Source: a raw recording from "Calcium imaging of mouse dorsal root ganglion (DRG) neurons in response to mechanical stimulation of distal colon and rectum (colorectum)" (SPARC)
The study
The authors keep mouse colorectum, spinal nerves and DRGs (T12 to S1) connected in warm Krebs solution, stimulate the colorectum mechanically and then chemically, and map which sensory neurons respond and in which ganglia.

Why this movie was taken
It is one of many recordings in the collection, not chosen for what it shows. It films the L1 ganglion of mouse 20200826 (zymosan group; sex and age not given). VGLUT2 sensory neurons express GCaMP6f, brighter when calcium rises; widefield. The file name suggests graded colorectal distension (15 to 60 mmHg), but this is not certain, and onset times are not recorded. Left: fluorescence as deposited, reduced in size. Right: the same field, aligned, showing each spot's rise over baseline relative to its surroundings (black none, white 6%), lightly smoothed; it hides field-wide changes, and focus shifts, movement or debris can light it up. Rings or crescents there when tissue shifts are probably dust on the optics. The 175 frames are one in 7 of 1225, so brief events can be missed. No time stamps (complete recordings in this series last about 30 to 35 s); scale unknown. Only a small share of a ganglion's neurons serve the colon.

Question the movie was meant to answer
Do any neurons in this ganglion change their calcium signal during the colorectal stimulus, and if so, which and when?

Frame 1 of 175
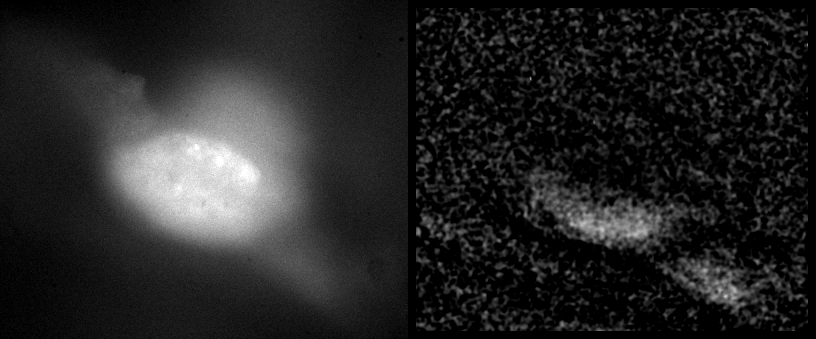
The L1 ganglion sits at rest or near it, an oval of packed sensory cell bodies joined at both ends to paler strands, presumably spinal nerve and dorsal root. Each neuron has a single process that splits, with one branch running to the periphery and the other to the spinal cord. In mice, colorectal afferents reach the thoracolumbar ganglia, including L1, mainly through the lumbar splanchnic nerve, mixed among many more neurons serving skin, muscle and other viscera. Stretch of the gut wall opens mechanosensitive channels in their endings. Spikes then travel to the ganglion and can invade the soma, where voltage-gated channels admit calcium and GCaMP6f brightens. Distension, if that is the stimulus here, should therefore light a few discrete cell bodies, and zymosan treatment may have altered their sensitivity.

A cluster of round somata along one edge already outshines the rest, but that may reflect more GCaMP6f or higher resting calcium, or simply better focus, rather than firing. The relative-change map shows a diffuse rise along the opposite flank and into one attached strand. It outlines no individual soma and crosses both cell bodies and nerve, so slight tissue displacement, defocus or early bleaching is likelier than neuronal activation. No single neuron can yet be called a responder.

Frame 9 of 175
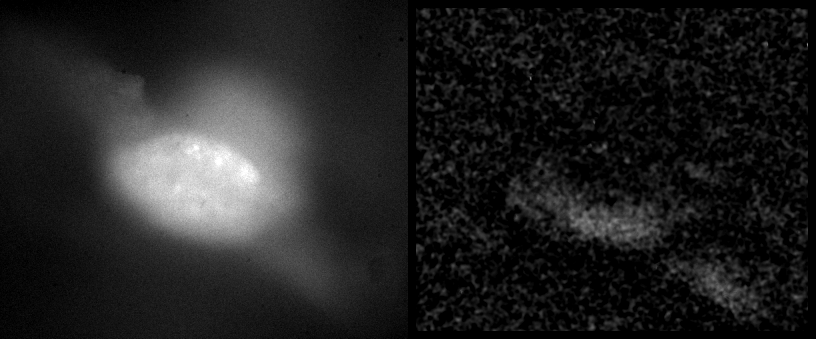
The ganglion probably meets the first pressure step at the end of this interval, yet no sensory neuron answers separately. The diffuse signal along its flank and in the attached strand holds for about seven sampled frames, then weakens in both together, by roughly 8% in the flank and 13% in the strand. If colonic afferents were firing, calcium should rise in separate somata among quiet neighbours; instead cell bodies and nerve dim in step, which fits the tissue being moved. The early bright band would then be the undisturbed state. A second recording of this ganglion dims and shifts at the same point in its sequence, so the timing is probably set by the stimulus rather than by chance settling. Bleaching is unlikely, because the surroundings on the flank side brighten slightly.

The faint specks in the map sit on two of the brightest somata and barely exceed the flicker, and a dim patch beyond the rim outlines no neuron. The bright cluster changes far less than the flank, which fits high resting fluorescence better than a new calcium rise.

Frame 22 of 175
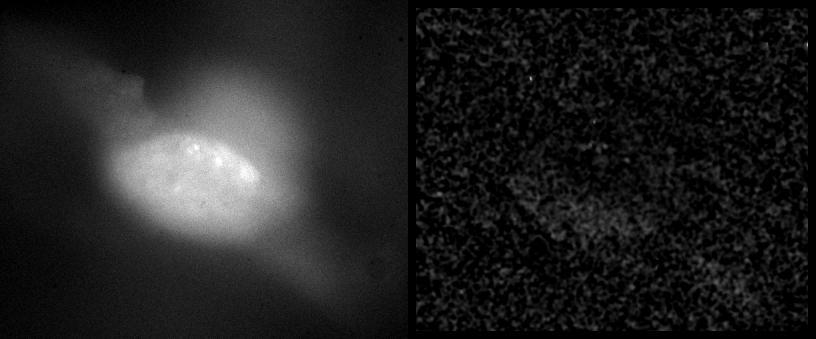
The ganglion stays displaced, and its neurons remain without a detectable response although the first distension has probably begun. The diffuse signal along the flank and in the attached strand keeps weakening together, with small fluctuations, and is nearly lost in the map by the end. It never breaks up into separate cell bodies. If the recording is of typical length, this interval spans about two to three seconds, long enough for a sustained afferent discharge to build visible calcium, yet no soma stands out. In lumbosacral ganglia a single spike usually raises GCaMP6f by more than 3% (PMC6513768), so colonic neurons in focus are either few or nearly silent at this first, presumably lowest, pressure.

The surroundings on the flank side grow slightly brighter while the flank dims, which bleaching would not do; continued movement under a held pull fits better. The specks over the bright somata recur without growing much. Those cells look slightly crisper against their neighbours, so sharper focus explains them better than calcium entry.

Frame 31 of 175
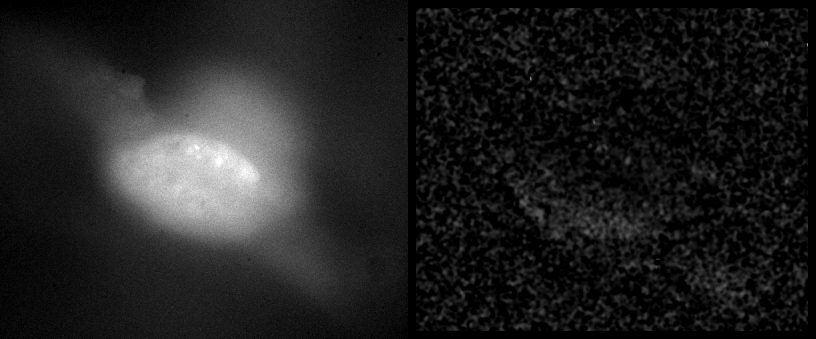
No neuron shows a clear calcium response; the ganglion holds its displaced position and reaches its dimmest level so far. Flank and strand fade to their lowest values, and a thin line appears along the ganglion's lower border. Firing afferents should brighten as separate round somata, whereas a line following the boundary fits the ganglion's bright edge lying slightly out of place over darker surroundings. The weak diffuse signal that reappears in the map at the very end is not matched in the fluorescence itself, which is still at its minimum; the map is smoothed over time, so it does not yet date a return.

The specks coincide with two bright somata that now stand out most from their neighbours. The upper cells are also at their crispest, so a small gain in focus explains them better than calcium entry. The dimming has lasted about four seconds, if the recording is of typical length, close to the five-second pressure holds used in related colorectal preparations (PMC6513768), so a sustained first distension is a reasonable guess.

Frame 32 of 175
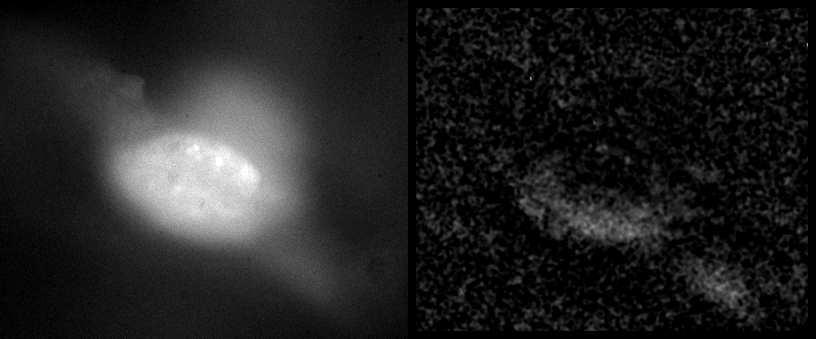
The ganglion springs back toward its starting state, probably as the first distension is released, and still no individual neuron is recruited. Within one sampled step, about 0.2 seconds if the recording is of typical length, the flank brightens by about 17% and the attached strand by 23%, close to their opening levels. GCaMP6f can rise that fast, so speed alone does not exclude calcium entry; the spatial pattern argues against it. Colonic afferents are a scattered minority, yet the flank brightens as a continuous band with no round soma standing out.

A synchronous volley in many labelled axons could brighten a nerve, but spikes running from periphery to cord should involve both attached strands, and the opposite one barely changes. The displaced state lasted about 23 sampled frames. A second recording of this ganglion and a labelled distension recording from an L2 ganglion in another mouse move at this same point, so a release of controlled pressure, transmitted through the attached nerves, is the likeliest cause. The pressure itself is not recorded here.

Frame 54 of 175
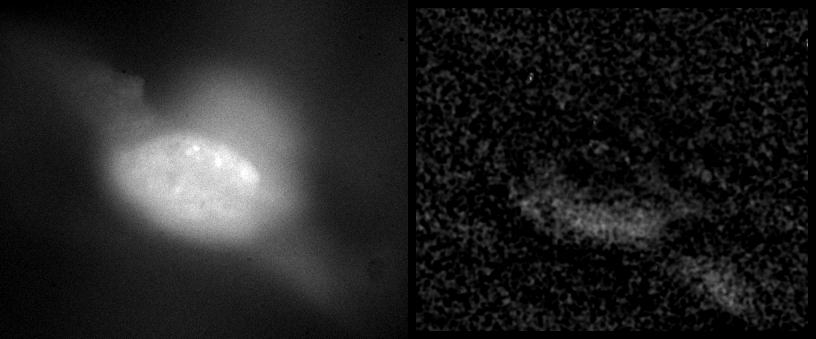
The L1 neurons still give no convincing discrete response, although a second pressure step probably begins during this interval. Flank and strand stay near their restored level for about eight sampled frames. The ganglion then jumps sideways by roughly half a percent of its length, and both regions fade gradually over the following two to three seconds, if the recording is of typical length. A rise with a slow fall resembles a GCaMP6f transient. But the fade starts with a shift of the whole tissue, and the band stays continuous, with no soma rising or decaying on its own schedule. The jump comes about 32 sampled frames after the first dimming began and coincides with movement in two other distension recordings, so a controlled second distension is likely.

One soma-sized spot in the ganglion's interior flickers up by about 2% for a single sampled frame before the jump. A spike could do this, but so could noise, and it does not repeat here. The specks over the bright somata persist without building. A faint round spot beyond the rim at the end is too weak and too brief to call a responding cell.

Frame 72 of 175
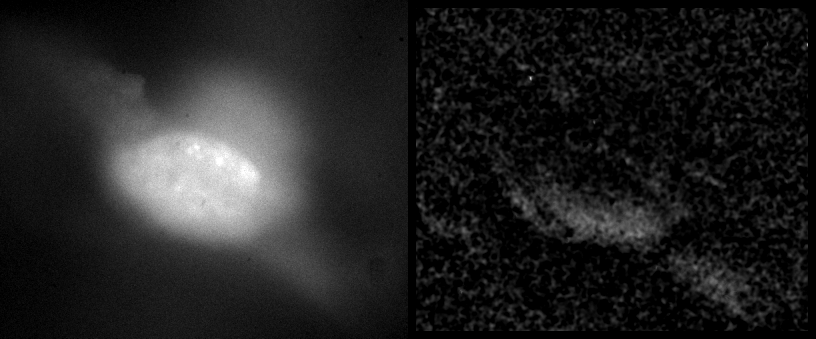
No L1 neuron is visibly recruited; the ganglion remains displaced and then springs back a second time. The signal in flank and strand weakens through the first half of the interval. It then rises in both together within one or two sampled steps as the ganglion slides back sideways, and eases slightly by the end. The band again stays continuous, with no soma keeping its own time course, so scattered colonic afferents still explain it poorly.

This return comes about six seconds after the previous abrupt one, if the recording is of typical length, and the displaced period lasted about 24 sampled frames, like the first. Two matched holds, both present at the same frames in another recording of this ganglion and in a labelled distension recording, point to two imposed distensions rather than bath flow or spontaneous contractions. If so, the first two pressures moved the ganglion without driving any clearly visible soma. The faint round spot beyond the rim loses its shape, becoming a loose patch and then a thin streak, so it was probably not a cell. The bright somata change little.

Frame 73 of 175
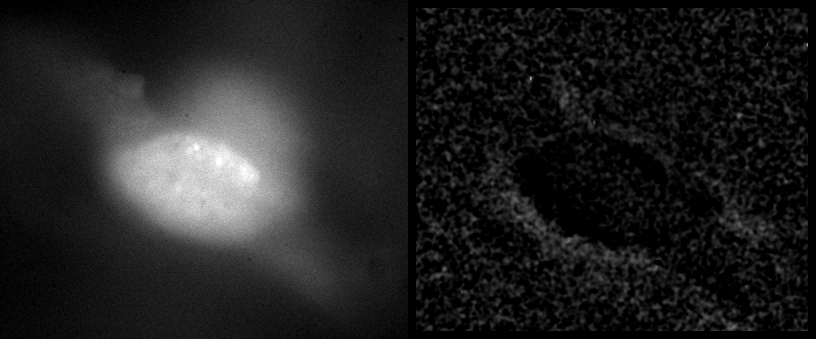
The ganglion begins to move again, probably at the start of a third distension, and no L1 neuron announces itself as a colonic responder. In this sampled step the flank and attached strand dim by about 4 to 5%, and the bright somata dim by only about 2%. The map shows a far larger change, with the band gone and a diffuse halo just outside the rim, but it averages over neighbouring frames and so overstates what has happened by this moment. Somata and nerve lose light together, which again argues against the earlier band being neuronal firing.

The step comes about 32 sampled frames after the second displacement began, the same spacing as between the first and second. It also coincides with movement in a second recording of this ganglion and in a labelled distension recording, so an imposed pressure step is likelier than bath flow or a spontaneous contraction. Uniform inhibition of the neurons is unlikely, because a drop in resting calcium would not brighten the surroundings. The bright somata keep their arrangement.

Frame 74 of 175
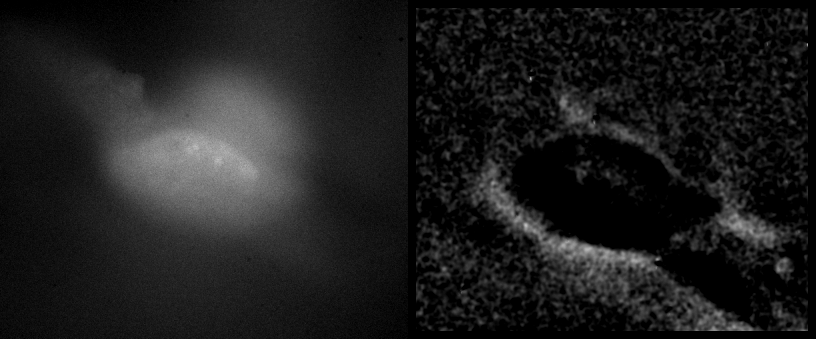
No L1 neuron shows a calcium response here. Instead, the whole ganglion abruptly loses fluorescence within one sampled step, about 0.2 seconds if the recording is of typical length. The lower flank and far strand lose about half their light and the bright somata about a third. The strand at the opposite end and the blurred lobe beside the ganglion lose only about a tenth. That lobe is itself ganglion: a second recording focused at another depth shows it packed with round somata. GCaMP6f in somata would not normally fall this fast or this synchronously when firing stops, and nothing suggests these neurons had been firing together.

The bright somata stay recognisable while the lower border softens, so the ganglion has probably tilted or dropped, its lower side most. Blur alone is not enough, however. The surroundings below the ganglion do brighten, but they gain only about a twentieth of what the ganglion loses, so light is lost and not just spread; the tissue may have tipped out of the excitation light or become shaded. A uniform lamp change would not brighten those surroundings. A third distension pulling harder on the nerves is the likeliest driver, and a colonic response could be hidden now.

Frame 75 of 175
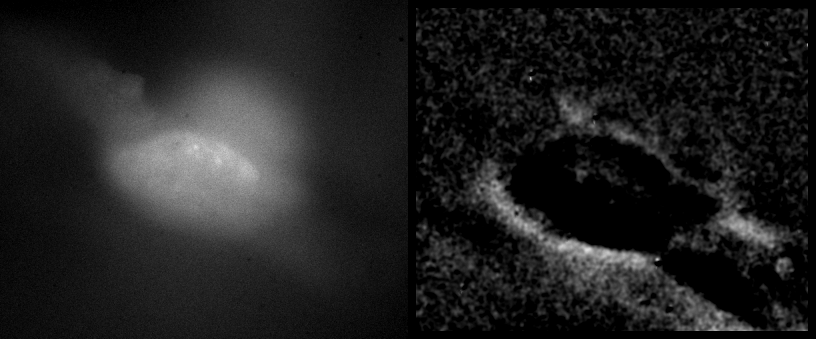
The ganglion rebounds partly from its abrupt drop, and still no L1 neuron gives a separate calcium response. Within one sampled step, the two brightest patches of somata and the cluster at the edge become clearer together, the lower border firms up, and the cell bodies regain about a fifth to a quarter of the light they lost. The bright somata keep their places, so tissue moving in depth or tilt explains this better than a sideways slide alone. One small point among them stands out more, but its neighbours and the ganglion's outline sharpen with it, so calcium entry into that cell need not be invoked.

Recovery is incomplete: in the map, the cell bodies and the far strand stay below baseline, and the rim persists. An overshoot that settles to a held position would be expected when a pull is applied suddenly, as at the onset of a pressure step, though changed illumination of the tilted tissue may contribute. A modest rise in a colonic neuron could remain hidden.

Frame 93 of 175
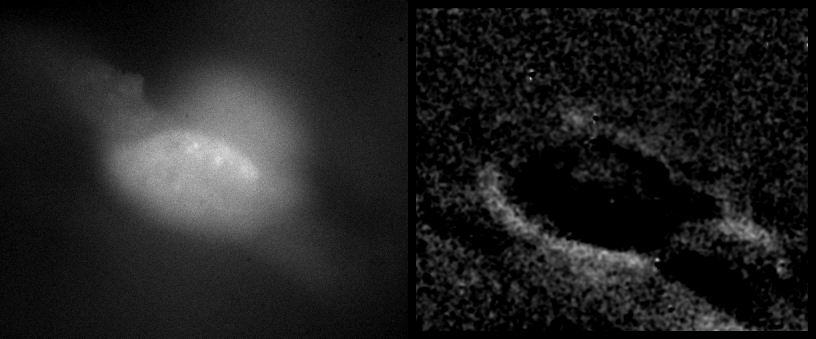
The ganglion is held in its displaced state, with no L1 neuron giving a clear calcium response of its own. Over about three seconds, if the recording is of typical length, the light from the cell bodies rises, dips and rises again by a few percent. The ganglion also creeps slowly along its nerves, and most somata and the far strand stay well below baseline. These changes are shared by the whole ganglion, which fits tissue under sustained tension creeping, and not recruitment of scattered colonic afferents. The duration already resembles that of the two earlier, gentler displacements, so this is probably a third pressure hold, and the larger movement fits a higher pressure.

A faint patch over the brightest somata strengthens a little midway, then fades again. It outlines no single cell and barely exceeds the flicker, so it is probably not calcium entry. With the ganglion dimmed and tilted, a weak response could be missed just when more afferents should be recruited.

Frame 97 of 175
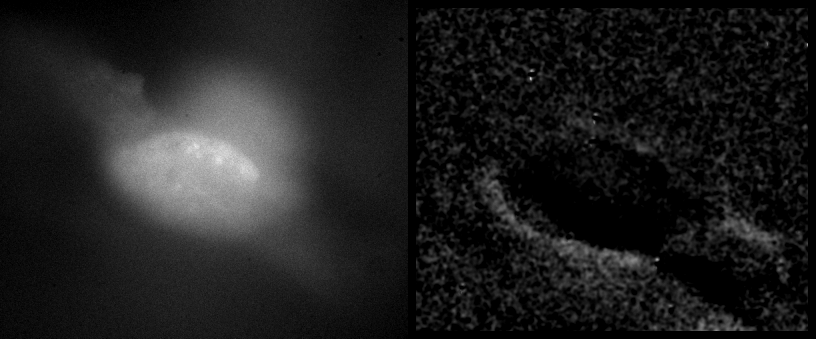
One soma-sized spot at the ganglion's upper border brightens briefly near the end of what is probably the third distension, the best candidate response so far but a weak one. Over about three sampled steps, roughly 0.5 seconds if the recording is of typical length, it rises to about 4% above its neighbours, then loses half of that in the next step. It is about as wide as the nearby bright somata, and the rise precedes any abrupt return of the tissue. In lumbosacral ganglia single spikes raise somatic GCaMP6f by more than 3%, with recovery in one to two seconds (PMC6513768), so one or a few spikes could look like this. But the spot lies on the ganglion's edge, and light from the cell bodies around it is fluctuating, so movement may have produced it.

Elsewhere the ganglion remains held down. Its cell bodies brighten by only a few percent, with small jumps shared by neighbours; the map's stronger fading of deficit and rim in the last frame comes partly from averaging over time. The faint patch over the brightest somata dissolves, which suggests uneven focus or tilt rather than firing there.

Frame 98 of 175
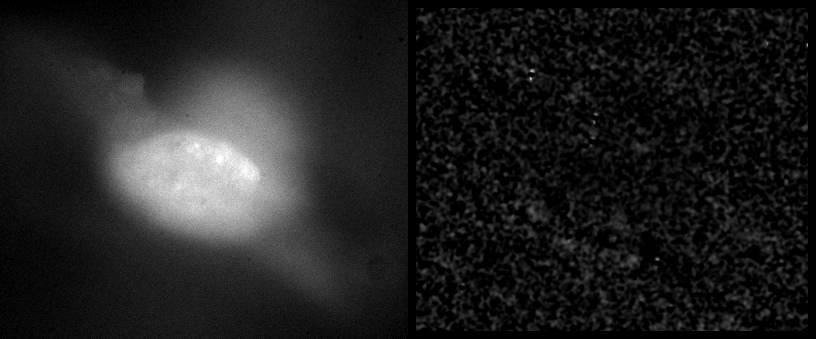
The ganglion springs most of the way back in one sampled step, probably as the third distension is released, and no L1 neuron is left with clearly raised calcium. Cell bodies brighten by about a quarter and sharpen together, the far strand reappears, and both the map's deficit and its rim sink into the background. The spot that brightened at the upper border has already fallen to about 1.5% above its neighbours.

The brightest somata return to almost the same places, while the out-of-focus lobe and near strand brighten by only a few percent. That unevenness fits tissue springing back in depth or tilt better than a uniform lamp change. The low state lasted about 24 sampled frames, four to five seconds if the recording is of typical length, matching the two earlier displacements. Two other distension recordings move at this point as well, so an imposed hold and release is the likeliest driver.

With the ganglion readable again, no soma stands clearly above baseline, which argues against a strong, lasting colonic response hidden during the low state. A brief or weak one could still have been missed.

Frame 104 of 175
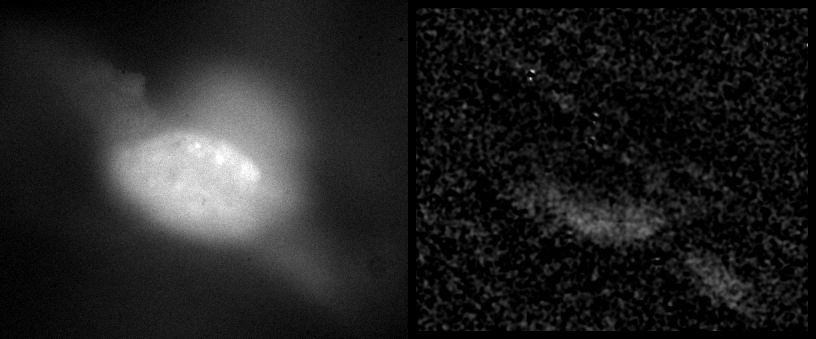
The ganglion settles toward its undistended state, and still no L1 neuron is individually recruited. The familiar band over its lower flank flickers up faintly, sinks back, then builds over the last three sampled steps, about 0.6 seconds if the recording is of typical length, with the far strand brightening alongside. GCaMP6f could rise at this pace, but firing colonic afferents should appear as separate round somata. This band stays continuous and returns to the same flank and strand as before the low state, while the bright somata change little.

Because the band was present at the start and came back after each earlier hold, it most likely marks the ganglion's resting position and not activity; the map's baseline lies somewhere between rest and full displacement. The return is incomplete. The ganglion stays about one percent of its length from where it sat before the third hold, as slack or creeping tissue might after a strong pull. The spot at the upper border flickers between about 0 and 2% above its neighbours without a new peak. A weak response within the band could be masked.

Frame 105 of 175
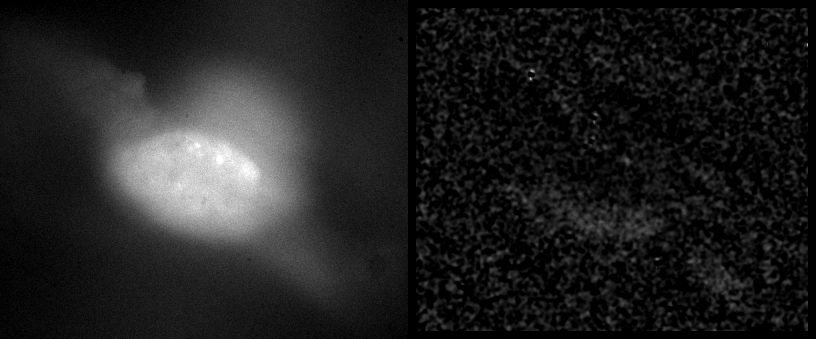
The ganglion begins to lose its resting appearance again, and no L1 neuron gives a calcium response of its own. In this sampled step, about 0.2 seconds if the recording is of typical length, the lower flank dims by about 5% and the far strand by about 7%, in step with each other. The map exaggerates the change because it averages over time. Cell bodies and nerve would not be expected to lose calcium together, so slight movement explains this better than firing that has stopped.

One faint point over a bright soma remains while the band dims. It was already there in the previous frame and has not clearly grown, so it probably reflects focus on a bright cell rather than calcium entry. The dimming is within the range of fluctuations seen since the last release and does not by itself show a new pull.

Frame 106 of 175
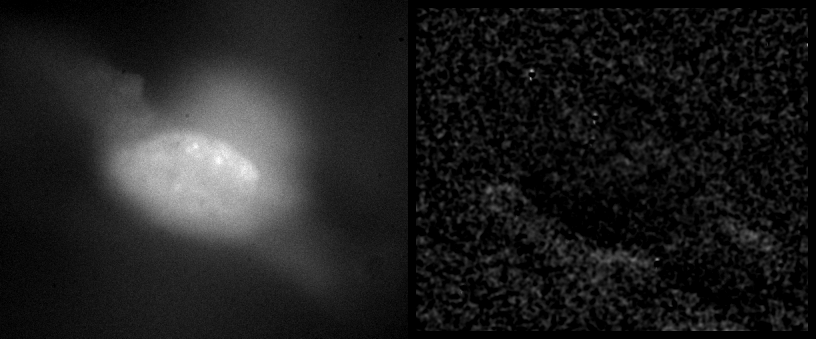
The ganglion is pulled away again, probably by a fourth distension, and no L1 neuron shows a calcium response. Within one sampled step, about 0.2 seconds if the recording is of typical length, the lower flank dims by about 15% and the far strand by 18%, and the cell bodies soften together. In the map these regions, which carried the band moments ago, now fall below baseline, while a faint rim appears outside the lower border. The same regions changing sign supports one movement in depth or tilt; firing that merely stopped would return somata to baseline, not push them under it.

Displacements have now begun four times, each about 32 sampled frames after the last, or roughly six seconds if the recording is of typical length. That regularity, shared frame for frame with a second recording of this ganglion and with a labelled distension recording in another mouse, fits four imposed pressure steps. Bath flow or spontaneous contraction would not be expected to keep such a schedule. The bright somata keep their arrangement, and a weak response could again be masked.

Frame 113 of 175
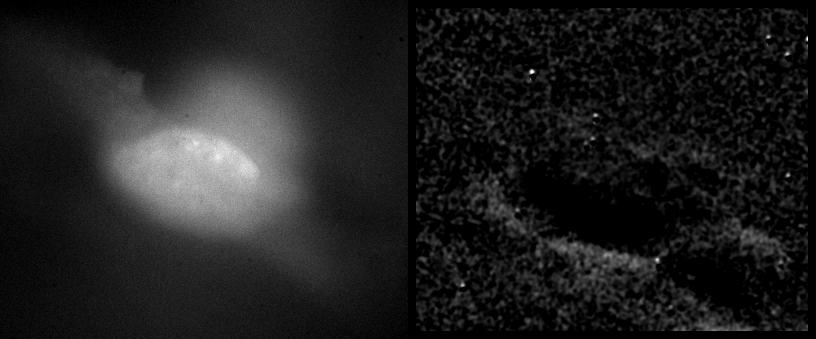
The ganglion sinks further into its low state under what is probably a continuing fourth distension, and no L1 neuron gives a clear calcium response. The cell bodies and far strand keep dimming gradually over the interval, about one second if the recording is of typical length. The whole ganglion also slides sideways by roughly 2% of its length, fastest in the first sampled step. The rim below the lower border sharpens and the brightest somata soften together. A fast displacement followed by continuing slide fits tissue creeping under sustained tension better than a passing twitch.

The spot at the upper border that brightened late in the previous hold is again slightly raised, by up to about 2% over its neighbours, but it fluctuates and has no clean onset, so edge movement explains it at least as well as firing. Pinpoints strengthen over the ganglion, at its lower edge and well outside it. Several coincide with dark specks on the optics, so they are not neurons; they show up when aligned tissue slides past fixed dust. Some of the point-like signals inside the ganglion may be dust as well. A weak colonic response could still be masked.

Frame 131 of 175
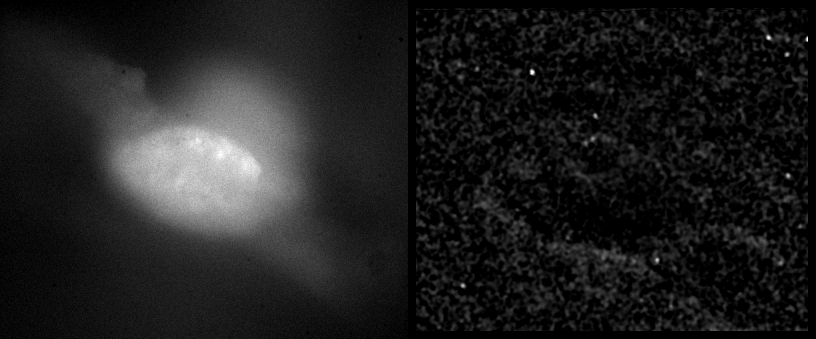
The ganglion holds its low state, then starts back as the fourth distension probably ends, and no L1 neuron gives a convincing calcium response. The deficit deepens for another second or so while the ganglion keeps sliding along its nerves. It then stays nearly level until the last two or three sampled steps, about half a second if the recording is of typical length. The return is partial: somata along the upper edge regain more than half of their lost light, but the lower flank and far strand only about a third, even though the map's deficit largely clears. At the same moment the ganglion jerks sideways by about 1% of its length.

This hold lasted about 24 sampled frames, like the other three, and its end matches movement in two other distension recordings, so a controlled step and release is likelier than contraction, bath flow or handling. A faint patch near the brightest somata appears during the plateau and vanishes on recovery, much as in the third hold. Calcium would usually clear more slowly, so uneven focus is likelier. The dust pinpoints persist, because the ganglion has not slid back; it now lies about 4% of its length from where it began.

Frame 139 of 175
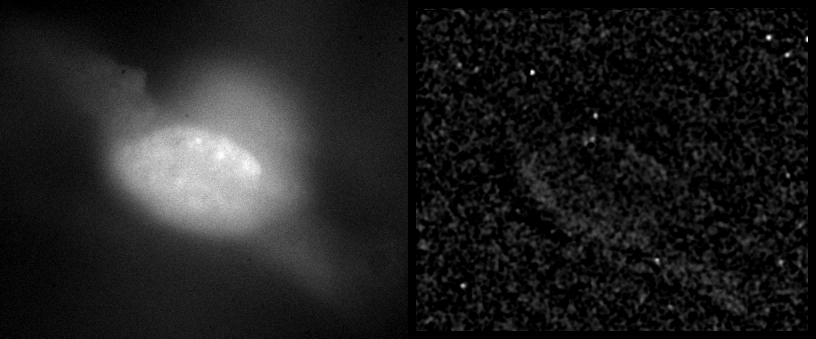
The ganglion recovers slowly after the fourth distension has probably ended, with no L1 neuron responding separately. Flank, far strand and somata brighten gradually together over about 1.5 seconds, if the recording is of typical length, and the rim below the border thins to a line. In the last few sampled steps a faint broad band returns over the lower flank, joined by the far strand. This band has accompanied each earlier return to rest. The recovery is still incomplete, because the flank remains nearly a fifth dimmer than before this hold, and the ganglion stays displaced sideways. The earlier, gentler pulls reversed abruptly, so the tissue probably slipped or crept during the strongest one.

A faint arc persists along the outer edge of the bright somata cluster. Calcium entry should fill round cell bodies, whereas this traces the boundary, so the ganglion's lasting displacement is likelier; a weak response there is not excluded. The spot at the upper border has returned to the level of its neighbours.

